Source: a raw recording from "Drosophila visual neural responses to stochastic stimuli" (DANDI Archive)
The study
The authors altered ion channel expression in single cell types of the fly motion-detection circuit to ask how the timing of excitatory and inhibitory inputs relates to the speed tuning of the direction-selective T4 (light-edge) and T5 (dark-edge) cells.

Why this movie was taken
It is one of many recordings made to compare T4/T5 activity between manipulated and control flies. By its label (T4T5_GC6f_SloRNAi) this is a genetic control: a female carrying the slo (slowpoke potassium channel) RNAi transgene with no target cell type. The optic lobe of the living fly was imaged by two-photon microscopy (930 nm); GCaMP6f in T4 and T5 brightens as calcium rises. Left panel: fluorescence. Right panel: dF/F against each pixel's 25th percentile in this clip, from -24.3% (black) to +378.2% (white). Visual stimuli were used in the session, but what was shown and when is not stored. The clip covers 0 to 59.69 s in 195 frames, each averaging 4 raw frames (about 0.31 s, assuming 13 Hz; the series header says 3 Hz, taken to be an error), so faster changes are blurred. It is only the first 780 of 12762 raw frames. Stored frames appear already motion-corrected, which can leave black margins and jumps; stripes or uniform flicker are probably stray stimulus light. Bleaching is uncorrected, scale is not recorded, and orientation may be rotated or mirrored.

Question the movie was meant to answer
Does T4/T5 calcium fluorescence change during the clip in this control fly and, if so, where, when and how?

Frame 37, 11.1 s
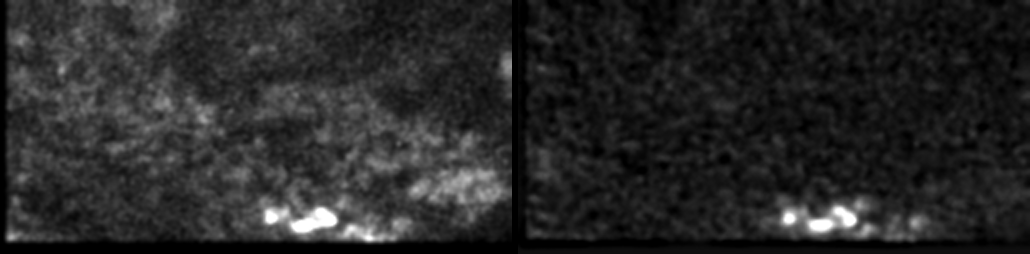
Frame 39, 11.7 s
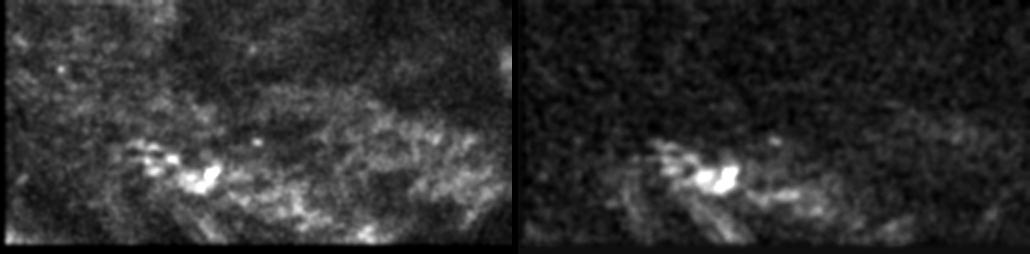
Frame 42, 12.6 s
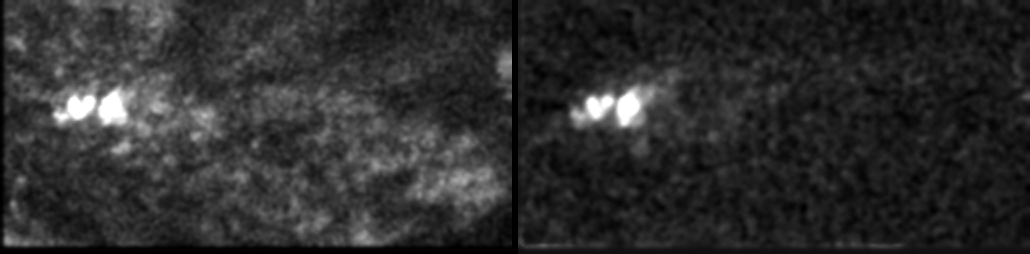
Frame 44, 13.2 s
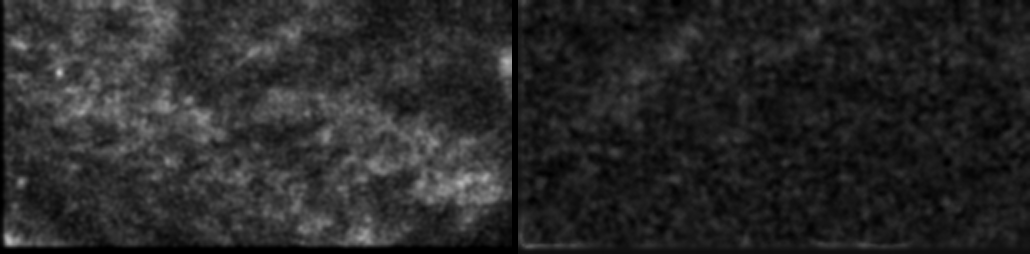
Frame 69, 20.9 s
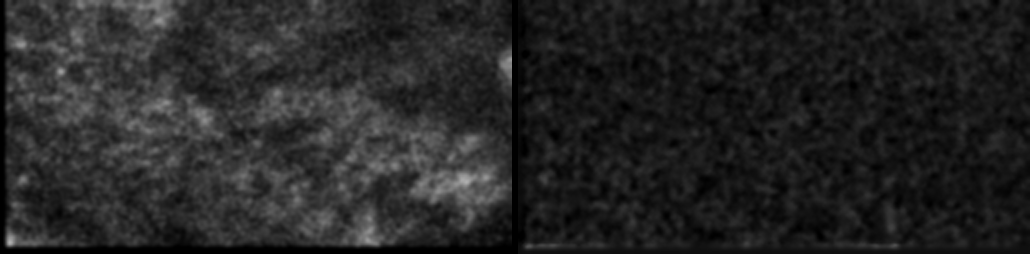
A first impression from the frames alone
Waves running inward and waves running back to the margin seem to use two adjacent, partly overlapping lanes. Seen: the cores of waves 1, 2 and 5 (inward; 11.7, 23.7-24.0, 59.7 s) lie along one side of the neuropil, while the early, strongest groups of waves 3 and 4 (outward; 33.8-34.2, 45.8-46.2 s) lie beside that path, displaced in the same sense. The lanes converge near the margin. The first strong groups of waves 3 and 4 nearly overlap, although the background suggests opposite contrast. Known: T4 and T5 cells of the same subtype end in the same lobula plate layer, and neighbouring layers can carry opposite directions. Inference: the plane may cut two adjacent, oppositely tuned layers, with ON and OFF cells sharing each. This goes beyond the notes, which say only that the varicosities differ and leave the layers unassigned.

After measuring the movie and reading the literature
Opposite motion signals use two neighbouring nerve-ending bands
In this one fly, calcium waves running one way and waves running the opposite way light up two side-by-side bands in a motion-detecting brain region, as expected if the image cuts two of the known direction-sorted layers of nerve endings.

What cannot be tested comes first: there is no layer marker, no stored stimulus, and only 780 of 12762 raw frames, so the decisive test (averaging all repeats) could not be run.

Five of five calcium waves in this control fly fit a two-band layout. Waves 1, 2 and 5 run inward from the lower margin; waves 3 and 4 run back. Because wavefronts are oblique, I compared waves in strips reached at equal phase. Wave 3 lies to one side of wave 1 in 8 of 8 strips and wave 4 to the same side of wave 2 in 7 of 7, with medians of 53 and 76 px in the doubled image. Same-direction medians are 0.5, 21 and 2 px, though single strips scatter up to 60. The bands nearly merge at the margin.

Background steps suggest light, dark, light, dark edges, wave 5 repeating wave 1. This is inferred. A direction map from waves 1 and 3 predicts the independent one from waves 2 and 4, r=0.70, above all 300 shifted maps, and removing phase leaves 0.71.

Some results went against the reading. Presumed contrast is also spatially reproducible (r=0.52), so it is patchy, not simply mixed. When responses are averaged over time rather than taken at their peak, direction and contrast agree about equally (0.55 and 0.49). The excerpt and the 0.31-s averaging can blur timing and hide repeats, but a sideways offset at equal phase is not expected from them. Motion (at most 4 px), saturation (at most 2.3%) and registration do not create the offset. Tilt of the imaging plane can change band width and overlap.

Among five other flies, paired bands are clear by eye in three. Direction clearly outranks contrast in three, is about equal in one and loses in one, 15982908, whose light-wave offset is also nil. The claim therefore holds for this fly and for some, not all, of the others.

The likeliest cause is textbook anatomy. T4 and T5 axons of a subtype end in one of four lobula plate layers, each carrying one direction, and sublayer-specific activity has been imaged in living terminals (PMC5047565). A plane through two adjacent, opposite layers predicts these bands. Layer numbers and the motion axis are untested. The source paper could not be opened and the record does not mention the map. The observation is real, its cause is well supported but inferred, and nothing about the bands is new.

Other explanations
(1) Entry-side strength or adaptation along the path (about 6%). For: the index also varies along phase (standardised slopes -0.34, -0.49). Against: it changes across the lane at equal phase in 7 of 7 well-filled strips (light r -0.39 to -0.75, dark -0.43 to -0.85), and map agreement survives removing phase. The small eighth strip (367 px) goes the other way for light, r=+0.60.
(2) A split mainly by contrast, e.g. medulla vs lobula dendrites (about 6%). For: contrast index r=0.52; equal to direction with time-averaging; 15982908 favours contrast. Against: in the main movie both presumed contrasts show the same two bands.
(3) Different edge positions or tilts for the two directions (about 4%). For: geometry not stored. Against: light and dark agree; same layout in 3 other flies.
(4) Motion, saturation or display (about 2%). Against: at most 4 px shifts and 2.3% saturation; unregistered peak maps give r=0.66.

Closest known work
Nearest opened: PMC5047565 (passages). Two-photon imaging of T4/T5 terminals; gratings in four cardinal directions activate specific lobula plate sublayers, which it says was already reported. Same: direction-sorted bands in living terminals. Differs: GCaMP5 and gratings, not presumed single edges; the passages read do not separate light from dark.
PMC7240302 (opened by passages): one subtype, one layer; T4 for bright, T5 for dark edges, citing Maisak et al. 2013. Differs: developmental study.
PMC6797552 (opened by passages): retinotopic T4 axon routes, background for travelling waves.
PMC4496578, PMC5997761, PMC6361130 (search abstracts only): same four-layer rule.
Maisak et al. 2013 was not opened.
Left as new: nothing about the bands. Reproducible light/dark patches inside bands are an unproved lead.

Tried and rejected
A straight-axis offset profile mixed phase with lateral position and gave inconsistent values for waves 2 and 4; replaced by equal-phase strips. Masked registration gave up to 4 px shifts during strong activity. One script failed. A first unregistered time-average test gave r=0.47 for direction and 0.53 for contrast in the main movie and only 0.12-0.15 for direction in three others. A check separated the causes: registration and normalisation matter little; replacing peak by time-mean weakens direction. A time-mean keeps weak, slow and off-lane signal, but I did not prove that is why. The 12762-frame averaging test could not be run, since only 780 raw frames are available. Single-varicosity mixing of T4 and T5 was not tested.

